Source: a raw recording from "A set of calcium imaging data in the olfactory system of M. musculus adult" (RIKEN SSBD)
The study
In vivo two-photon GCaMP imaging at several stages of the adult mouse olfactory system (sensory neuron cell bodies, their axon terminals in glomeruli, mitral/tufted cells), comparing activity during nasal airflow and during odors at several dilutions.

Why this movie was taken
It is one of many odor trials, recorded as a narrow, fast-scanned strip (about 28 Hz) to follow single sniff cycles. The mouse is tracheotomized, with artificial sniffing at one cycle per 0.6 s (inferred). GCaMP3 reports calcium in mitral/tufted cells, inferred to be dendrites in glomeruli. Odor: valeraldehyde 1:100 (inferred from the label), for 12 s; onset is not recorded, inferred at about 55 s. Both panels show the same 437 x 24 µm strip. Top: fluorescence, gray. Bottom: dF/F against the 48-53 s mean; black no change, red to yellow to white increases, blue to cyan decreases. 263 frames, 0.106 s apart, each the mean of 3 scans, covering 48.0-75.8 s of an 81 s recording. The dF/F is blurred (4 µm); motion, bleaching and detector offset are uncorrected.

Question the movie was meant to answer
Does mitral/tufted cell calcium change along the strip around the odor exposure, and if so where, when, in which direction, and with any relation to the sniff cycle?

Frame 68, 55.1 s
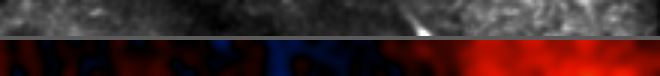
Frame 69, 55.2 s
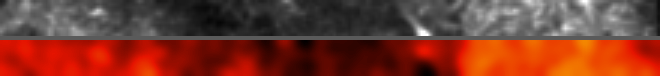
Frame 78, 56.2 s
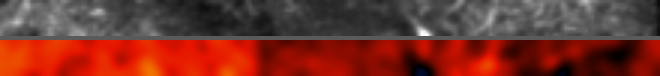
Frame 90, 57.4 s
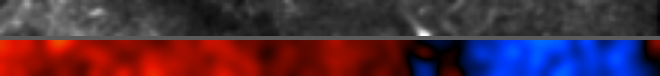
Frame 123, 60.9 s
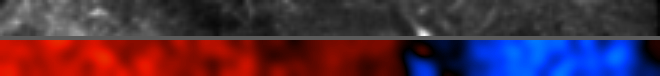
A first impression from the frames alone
The onset burst and the overshoot may be two flanks of one non-monotonic concentration response. Seen in frames: the territory is excited for under 1 s at onset, silenced below its airflow troughs while odor is presumed high, and excited again as odor is presumed to clear. Established knowledge: strong odor can drive sensory neurons into depolarization block, and strong input also recruits glomerular inhibition. Inference: a very sensitive glomerulus would fire as concentration rises, shut down at 1:100 and fire again as residual odor washes out. This would explain the transient, the lost airflow rhythm, the delayed recovery and the overshoot without a separate rebound process. The territory also responds first although it lags under airflow, which fits high sensitivity. The notes did not consider this.

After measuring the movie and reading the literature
Burst, silence, then overshoot around one odor
In four of four trials one patch of mouse olfactory bulb lit up briefly when a strong odor arrived, went quiet while neighboring tissue stayed active, and came back brighter in its ordinary breathing rhythm, but whether leftover odor caused that comeback could not be tested with the movies available.

The decisive tests, weaker dilutions, an odor trace and sensory-terminal imaging, could not be run, so the proposed cause is neither established nor excluded.

The sequence itself is real. In four of four trials at one dilution, one textured territory of mitral/tufted dendrites answers the odor with a brief burst, falls to about -0.4 dF/F with its sniff rhythm nearly gone, and returns to about +0.8 with twice its former rhythm. The left territory stays excited and rhythmic until about 67 s. Opposite changes within the same scans, with sub-pixel drift, exclude bleaching, movement and display processing for the sequence. These are repeats of one territory, presumably in one mouse.

The first reader proposed that burst and overshoot are two flanks of one non-monotonic concentration response. Some evidence fits. The territory leads its neighbor by about 0.1 s at onset, though it lags by 0.08 s under airflow. Sensitive mitral/tufted glomeruli are known to be the most non-monotonic (PMC11908152). And a static model fits the territory's recovery well, with R2 of 0.96-0.99.

Other evidence strains it, in four of four trials. By the third odor sniff the territory is below baseline while the neighbor is still strongly excited. At offset, the neighbor falls through its intermediate levels while the territory stays at its floor, recovering later. The overshoot has the airflow timing within the sniff to about 6 ms, and the measure would have shown a 50 ms advance. To fit both territories, the static model needs the neighbor to respond with Hill coefficients of 16-66 and, when a persistent tail is allowed, 13-59% of the odor to linger. Against my reading, the neighbor is an imperfect gauge of concentration, its raw signal peaks after the first sniff, weak odor could mimic airflow timing, and the overshoot declines slightly.

I lean, at about one in two, to a time-dependent shut-off followed by release, with airflow-driven activity returning at higher gain. That is inference. Inhibition in the bulb and adaptation or depolarization block in the nose remain indistinguishable.

The nearest known result I opened is PMC3578271: odor-inhibited juxtaglomerular cells can rebound above baseline after offset. PMC8059884 shows adapting and biphasic glutamate input to mitral/tufted dendrites. What is left as new, within the passages read, is the combined burst, silence and overshoot across a whole territory in airflow phase. The source paper was not accessible, and the file name suggests that it may plot these trials.

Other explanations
1. The proposal: one non-monotonic concentration curve crossed twice, residual odor driving the overshoot. About 28%. FOR: T leads by about 0.1 s at onset; static model fits T after offset; sensitive glomeruli are the most non-monotonic (PMC11908152). AGAINST: points a-d; very steep L and long-lasting odor required. Untested: dilutions, odor trace.
2. Contained in the 52%: sensory adaptation or depolarization block with slow recovery and no residual odor, about 22%. FOR: high concentration makes glutamate input more adapting, including in the most sensitive glomerulus (PMC8059884). AGAINST: no sensory imaging; adaptation alone does not predict a doubled rhythm.
3. Contained in the 52%: bulbar inhibition then rebound or release, about 30%. FOR: neighbors active during suppression; rebound spiking after odor inhibition is known in juxtaglomerular cells (PMC3578271). AGAINST: T stays at floor after L declines; PMC8059884 found M/T suppression nearly always matched by reduced glutamate.
4. Motion, focus, bleaching or processing artefact. About 2%.
5. Other, including airflow or valve changes and mixtures of 1-3. About 18%. L's rhythm is about half its baseline amplitude after odor in the three trials printed in a check, so a flow change would have to act oppositely on T and L.

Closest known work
NEAREST: PMC3578271 (passages opened). Juxtaglomerular neurons in mouse bulb have odor OFF responses; odor-inhibited cells resume firing rapidly at offset and 4 of 7 rebound above prestimulus rate. Same: inhibition then overshoot. Differs: interneurons, single cells, no onset burst shown, no artificial sniff rhythm. Left as new, within what I read: burst, silence and overshoot together across one mitral/tufted territory, 4 of 4 trials, with the overshoot in airflow phase.
PMC11908152 (passages opened): 39% of categorized M/T glomerular responses rise then fall with concentration, and sensitivity predicts the fall. Same: the proposed static relation. Differs: several concentrations compared; authors say the fall is not rapid adaptation but a smaller, still excited response; no within-trial flip to silence or overshoot seen in the passages read.
PMC8059884 (passages opened): glutamate input to M/T dendrites can be transient, suppressed or biphasic (3.5% of pairs), and many sustained responses become adapting at high concentration. Differs: short odor, no overshoot seen in the passages read.
PMC5890244 (passages opened): concentration can attenuate or reverse excitation in single M72 M/T cells. Differs: first sniff, spikes.
PMC8275716 (passages opened): excitatory and inhibitory M/T calcium responses; no overshoot match.
PMC4585128 (abstract only): habituation after 30 s odor.
PMC6666444 and PMC4633092: tried, not in the open collection.

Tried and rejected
Simple threshold onset gave T and L the same frame in the three trials printed, because baseline rhythm inflated the threshold; subtracting the fitted rhythm revealed T's lead. T's onset half-rise in a check was discarded because it caught preceding airflow sniffs. T's small odor-period rhythm was rejected as its own because it has L's phase. Spatial maps do not discriminate: burst 1 correlates with the overshoot at 0.64-0.83, but airflow and resting brightness do so at 0.72-0.83. L's phase does not separate odor from airflow, since odor did not shift it. A slightly earlier T phase during early recovery (0.02-0.04 s) goes the proposal's way but comes from a short, steep window. My first claim that L's drive is maximal in sniff 1 was narrowed because raw fluorescence does not show it. My claim that static concentration coding is unsupported was softened because a joint static model fits T after offset.

